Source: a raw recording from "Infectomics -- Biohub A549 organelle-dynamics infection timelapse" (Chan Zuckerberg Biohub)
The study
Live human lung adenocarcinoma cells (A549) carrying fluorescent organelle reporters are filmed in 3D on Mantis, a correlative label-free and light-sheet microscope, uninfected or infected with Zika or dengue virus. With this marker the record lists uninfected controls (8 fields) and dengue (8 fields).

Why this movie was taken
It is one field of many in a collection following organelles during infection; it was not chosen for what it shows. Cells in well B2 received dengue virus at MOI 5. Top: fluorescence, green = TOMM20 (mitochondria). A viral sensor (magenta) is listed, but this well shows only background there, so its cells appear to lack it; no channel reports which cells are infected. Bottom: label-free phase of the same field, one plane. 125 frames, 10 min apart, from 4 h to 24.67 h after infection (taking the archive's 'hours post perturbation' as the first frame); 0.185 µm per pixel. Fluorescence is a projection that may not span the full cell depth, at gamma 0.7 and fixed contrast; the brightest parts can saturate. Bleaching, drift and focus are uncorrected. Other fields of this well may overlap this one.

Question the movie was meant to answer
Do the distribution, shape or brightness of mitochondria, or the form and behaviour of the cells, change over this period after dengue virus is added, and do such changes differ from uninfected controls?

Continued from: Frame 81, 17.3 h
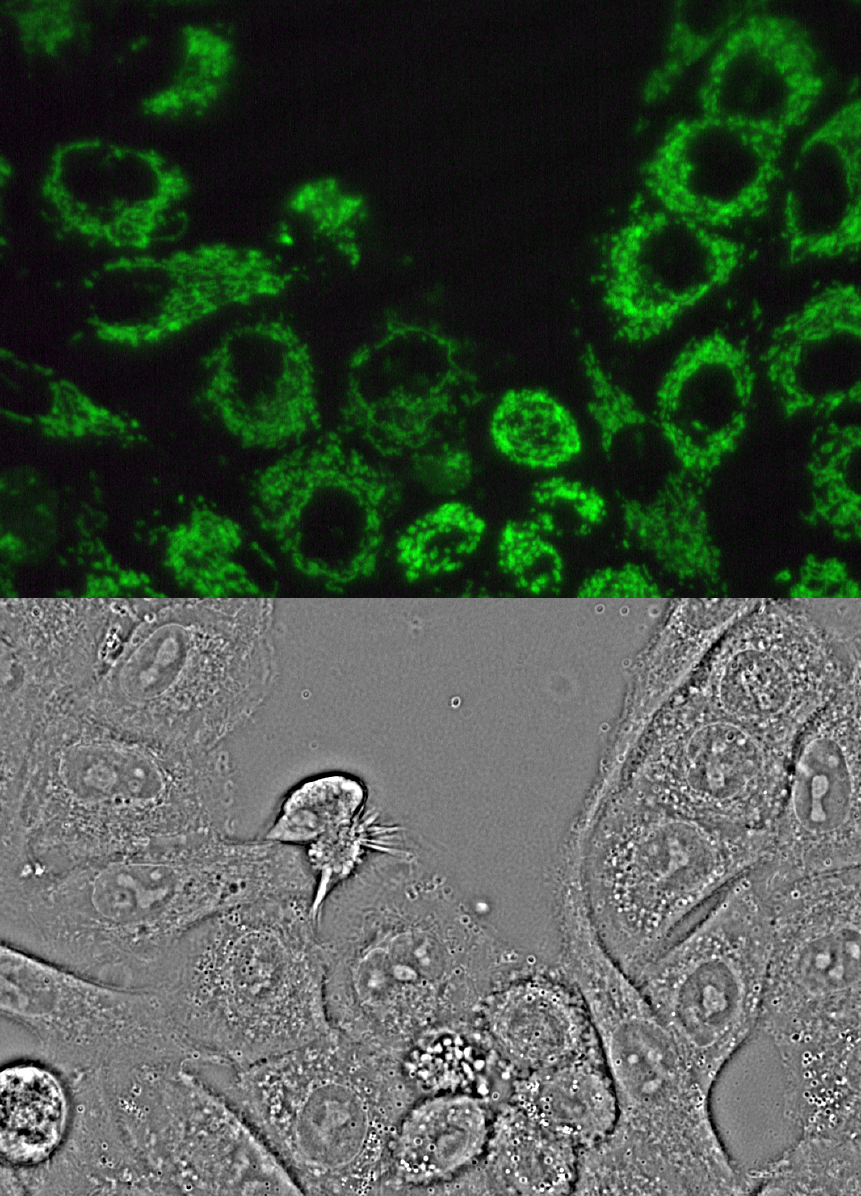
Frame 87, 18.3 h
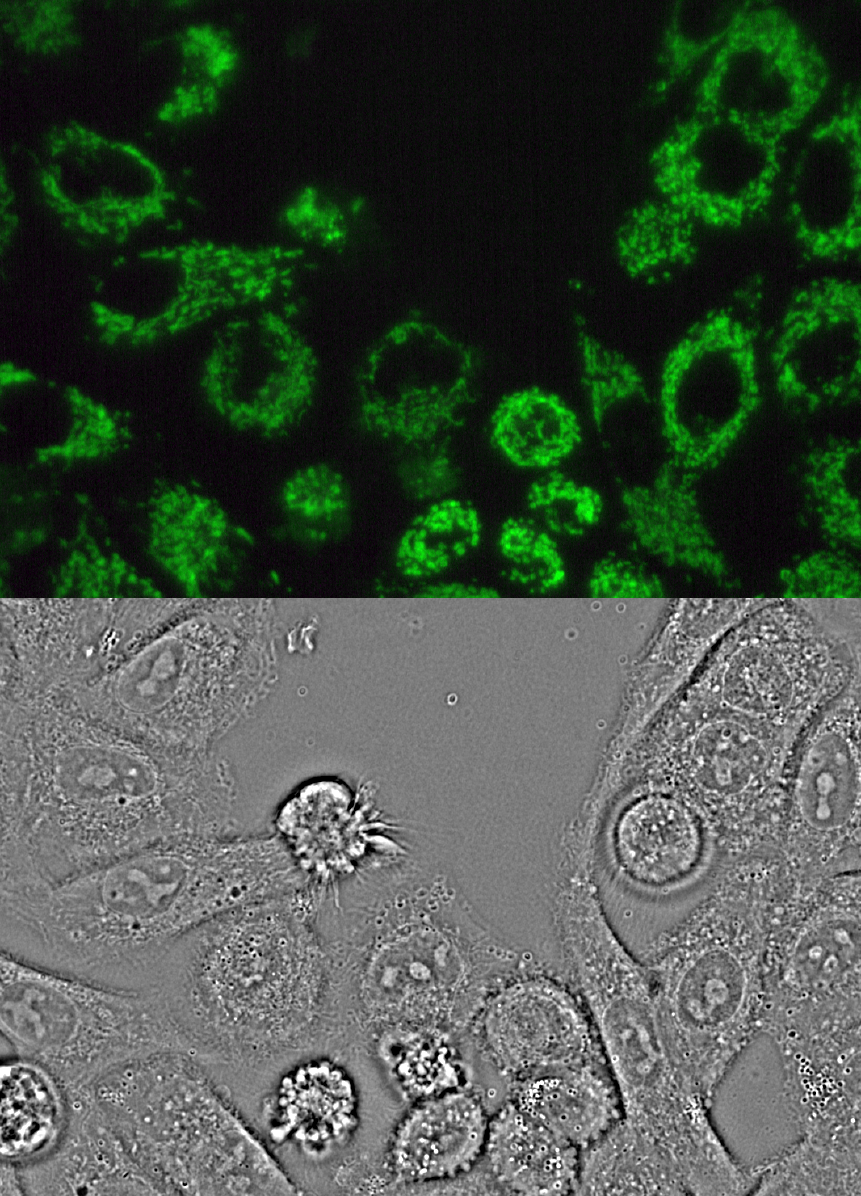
A fourth cell collapses, the flat one beside the vesicle-laden cluster, probably by apoptosis. It is still spread at 17.7 h, with a nucleus and an open ring of mitochondria, but by 17.8 h it has contracted into large blebs, and by 18.0 h it is a compact, bleb-covered ball. Its TOMM20 shrinks to a clump with a surrounding haze, probably partly out of focus. As in the lower-left cell, no obvious network collapse came first, so the execution phase is fast compared with any visible mitochondrial warning.

The gap-bordering cell withdraws its fan-like lobe and is again a blebbing sphere with clustered mitochondria, so the lobe was not sustained respreading and its death again looks likely.

In the right-hand column, a compact cell instead rounds smoothly by 18.2 h, and its mitochondria scatter across the nuclear area by 18.3 h. Without blebs, this probably marks mitotic entry, though no chromosomes are resolved. Death and probable cycling therefore coexist; infection status could differ between these cells, but remains unknown.

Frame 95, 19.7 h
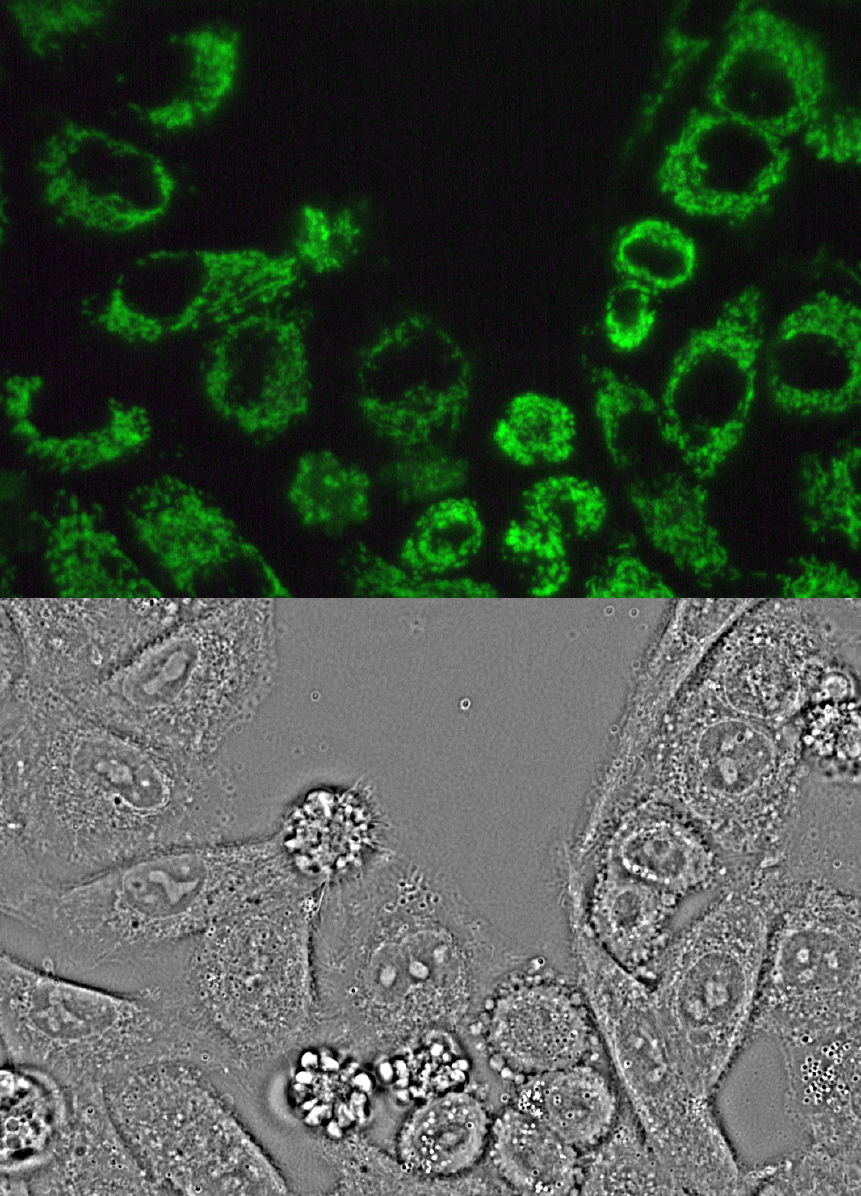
The compact cell in the right-hand column completes the fifth division seen here, confirming that its smooth rounding was mitotic entry. It is one sphere at 18.5 h and two daughters, visibly unequal in size, at 18.7 h. Scattered TOMM20 pieces form rims by 19.2 h, and by 19.7 h both daughters have flattened around clear nuclei, with brighter, more continuous mitochondria, as expected if networks reassemble after mitosis. The lower daughter looks smaller, though depth may exaggerate this.

At the right edge, a fifth cell collapses at the same time, probably by apoptosis. It is still spread with a normal-looking nucleus and an open mitochondrial ring at 18.5 h, but is a cluster of blebs at 18.7 h, again without obvious mitochondrial warning.

The rounded vesicle-rich cell keeps its mitochondria in a beaded disc and its fringe of small vesicles or blebs, so this stressed state is lasting without collapse. The swollen lower-left cell develops large clear vacuoles, consistent with late degeneration. Deaths continue beside successful division, but infection status remains unknown for both.

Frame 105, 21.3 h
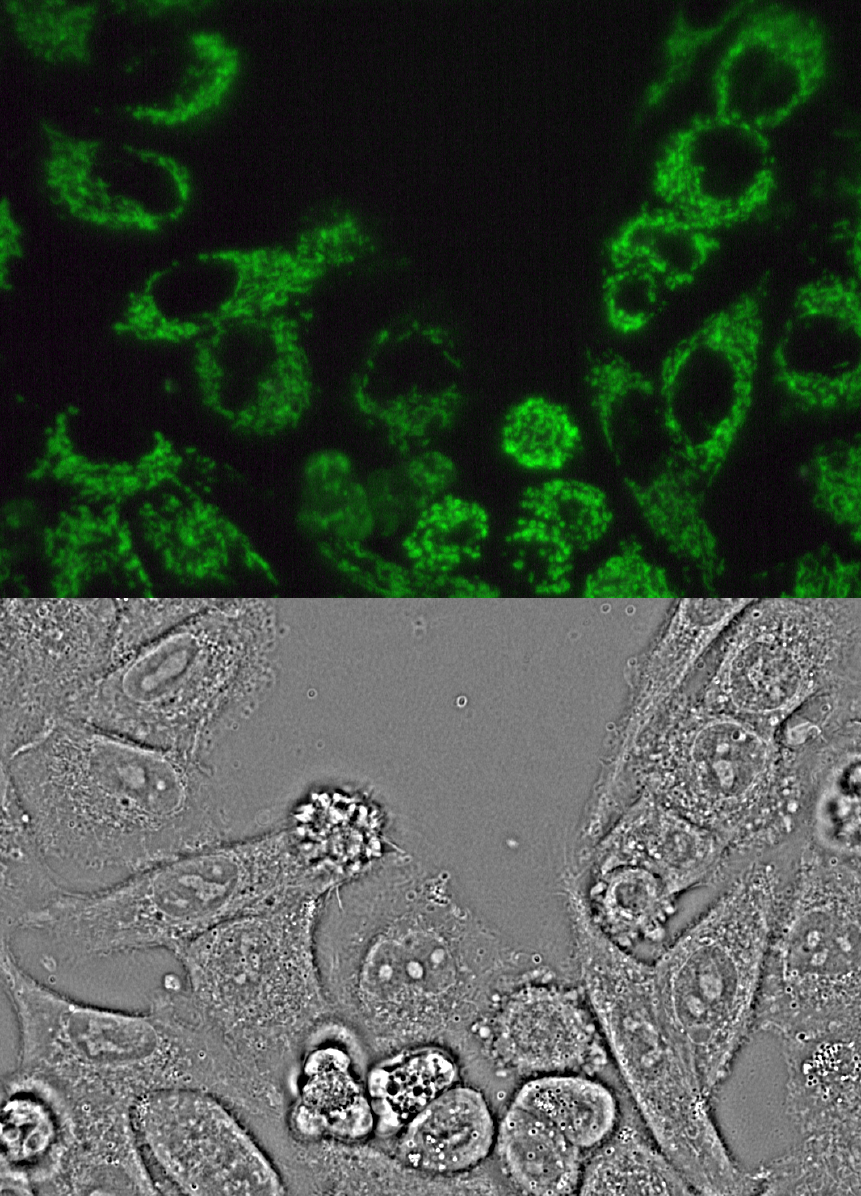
The two dead cells in the vesicle-laden cluster move from blebbing to swelling: their many small blebs merge into a few large, smooth lobes between 20.2 and 20.8 h, and TOMM20 changes from dots in a haze to mostly diffuse signal. This suggests membrane failure and secondary necrosis, as in the lower-left cell, though the rounded bodies are partly out of focus. The gap-bordering cell stays tightly blebbed with visible mitochondria, so the deaths are not synchronous.

Their living neighbours low in the cluster round behind smoother, sharper edges, and their mitochondria separate into distinct beads by 21.3 h. Spread cells keep filaments in the same frame, so local fission or swelling under stress is likely.

The smaller recent daughter develops a fringe of blebs by 21.3 h, yet keeps its mitochondrial ring; its sister spreads and its rim opens into shorter pieces. Completing division therefore may not have secured this daughter's survival. Whether dengue drives this remains unknown.

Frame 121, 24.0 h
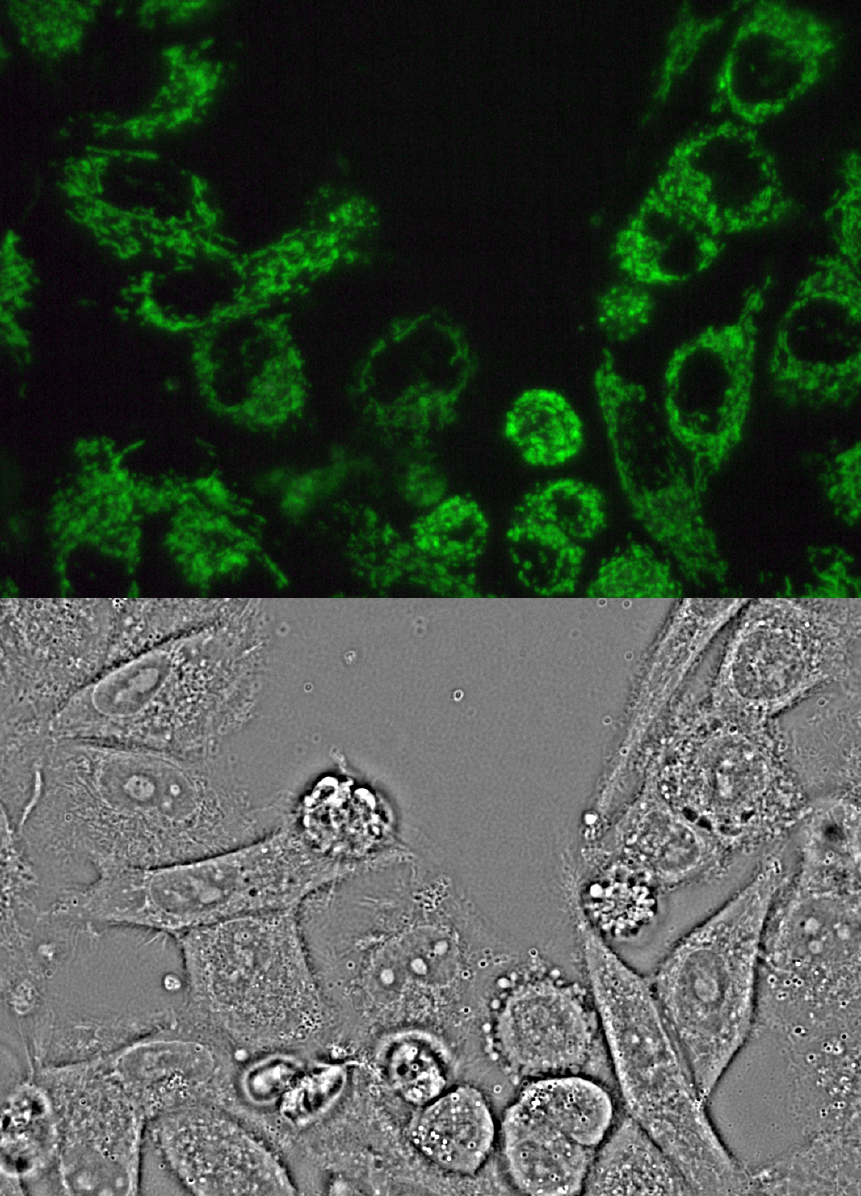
The smaller recent daughter dies, the sixth collapse seen here and probably apoptotic. It keeps its bleb fringe and mitochondrial ring through 22.7 h, but at 22.8 h a large bleb balloons and the ring breaks up, by 23.2 h it has lost its nuclear outline in a mass of blebs, and by 24.0 h it is a compact ball with TOMM20 in a dim patch. It therefore began to collapse roughly four hours after division, with hours of blebbing as warning, unlike the abrupt earlier deaths. Its sister keeps a nucleus and mitochondria, so whatever triggered this did not act equally on both. The cell above them draws in behind a ragged edge by 24.0 h, possibly stressed.

The two corpses beside the vesicle-laden cluster diverge. The flat cell that collapsed at 17.8 h slumps into refractile fragments with smeared TOMM20, consistent with membrane failure, whereas the cluster's first dead cell rounds into a smooth body with dark vacuoles. The living vesicle-rich cell still holds its beaded disc and bleb fringe, so this stressed state can last hours.

Spread cells keep filaments, so death is selective; whether dengue selects these cells is unknown.

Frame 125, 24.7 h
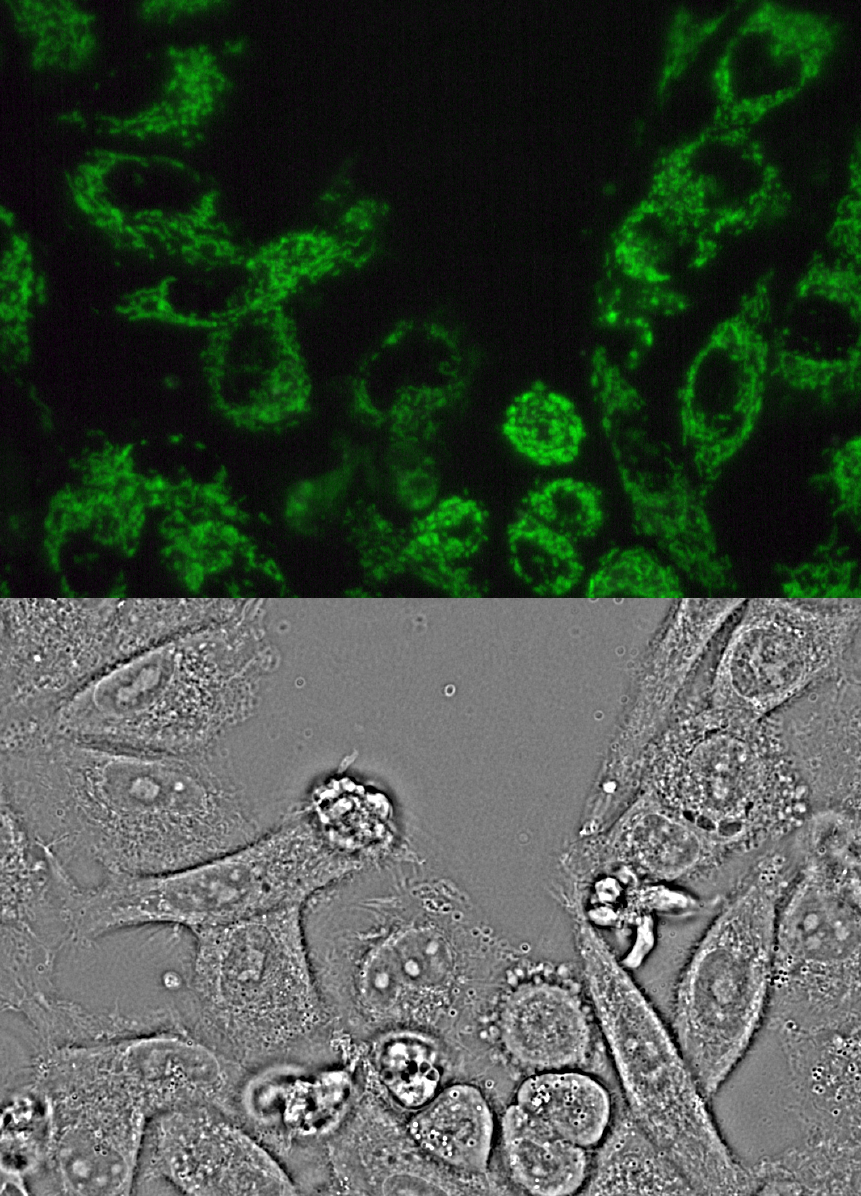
The dead daughter breaks apart, probably into apoptotic bodies. Its compact ball of blebs loosens by 24.3 h, and the blebs stretch into radiating lobes by 24.5 h. By 24.7 h it has split into a few long, refractile pieces, and its TOMM20 patch has dispersed into separate dots among them. Mitochondria are probably parcelled into the fragments as the cortex and cytoskeleton give way. The gap-bordering cell remains a bleb-covered sphere about ten hours after collapsing, so disassembly differs greatly between cells.

The daughter's sister survives with a clear nucleus, though its mitochondria gather to one side. The cell above keeps its nucleus but carries larger vesicles or blebs along its ragged edge, suggesting continuing stress. The vesicle-rich cell still holds its beaded disc.

At the end, spread cells retain filamentous networks while rounded cells show beads or clumps. This pattern tracks cell state, and attributing it or the deaths to dengue would require infection labelling and comparison with uninfected fields.

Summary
These A549 cells keep mitochondria mostly around the nucleus and rearrange them as they crawl, divide or die. From 4 to about 14 h they spread and migrated, and their mitochondria shifted between rings, crescents and bands, probably by microtubule transport and nuclear movement. Cells divided at about 6.8, 7.8, 10.3, 11.3 and 18.7 h; another at the left edge may have divided outside the field near 14.2 h. Mitochondria scattered as short pieces at mitotic rounding, entered both daughters and re-formed perinuclear rims within roughly an hour, consistent with fission followed by renewed fusion.

No collapse was seen before 14 h. Six cells then collapsed, starting at about 14.3, 14.7, 15.8, 17.8, 18.7 and 22.8 h, probably by apoptosis. Their bodies blebbed and TOMM20 contracted into clumps. Some corpses later swelled, suggesting secondary necrosis; one daughter fragmented, and one cell remained a blebbing sphere for ten hours. Several living cells rounded and carried beaded mitochondria, while spread neighbours kept filaments to 24.7 h.

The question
This movie answers partly. Mitochondrial arrangement and cell behaviour do change: the 4.0 and 8.2 h frames show intact cells, 14.0 h precedes the deaths, and 17.3 and 24.7 h show collapsed cells and rounded cells with beaded or clumped TOMM20. Spread cells show no uniform fragmentation, elongation or collapse, so shape follows cell state.

Compared with controls, death is the clearest difference. In three uninfected fields sampled at intervals, I found one unambiguous blebbing collapse, at about 19 h. A second field of this dengue well had at least four blebbed corpses, mostly after 16 h, and a dengue field in another well had one or two. Strongly refractile texture rose from about 1–2% of the field to about 4% here by 20 h and stayed below 2% in controls after 14 h. The brightest 1% of TOMM20 signal fell by about 40% here and 30% in the other dengue well, against 17–25% in controls, but flattening, corpses, density and well-to-well reporter levels could explain that, so no loss of protein is claimed. Divisions occur in both conditions, and one control also has rounded, ragged-edged cells. The controls come from one well and overlapping fields are not independent, infection is not marked in any cell, and other work found no significant lysis of dengue-infected A549 cultures at 24 h (PMC4696832), so a dengue cause is plausible, not shown. Light stress alone explains the difference poorly if controls were filmed alike.

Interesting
1. Five of the six dying cells collapsed within 10–20 minutes without an obvious prior change in their networks; in three of four cells measured, network area and texture showed no clear trend over the preceding two hours, and the fourth, at the field edge, shrank about 20% in its last hour. Mitochondrial function may fail before shape, or death may start elsewhere. Timing is fairly certain, mechanism is not. Test with a membrane-potential dye, a caspase-3 reporter and caspase inhibition.

2. The four small, rounded, beaded cells low in the island are the daughters of the 6.8 and 7.8 h divisions, followed at 10–20 min steps to the first deaths, and one kept a bleb fringe from about 14.8 h to the end without collapsing. Shared lineage, crowding or local infection could create this lasting stressed state. Confidence in the lineage is good, in the cause low. Test by staining tracked cells for dengue NS3 or double-stranded RNA.

3. The smaller daughter of the 18.7 h division was blebbing by 21.3 h and began to collapse at 22.8 h, while its sister survived. The pair already differed in size when first separate. Unequal inheritance of virus, damage or volume might explain this, but one pair is weak evidence. Test by measuring daughter volumes and viral load across many divisions, with uninfected controls.

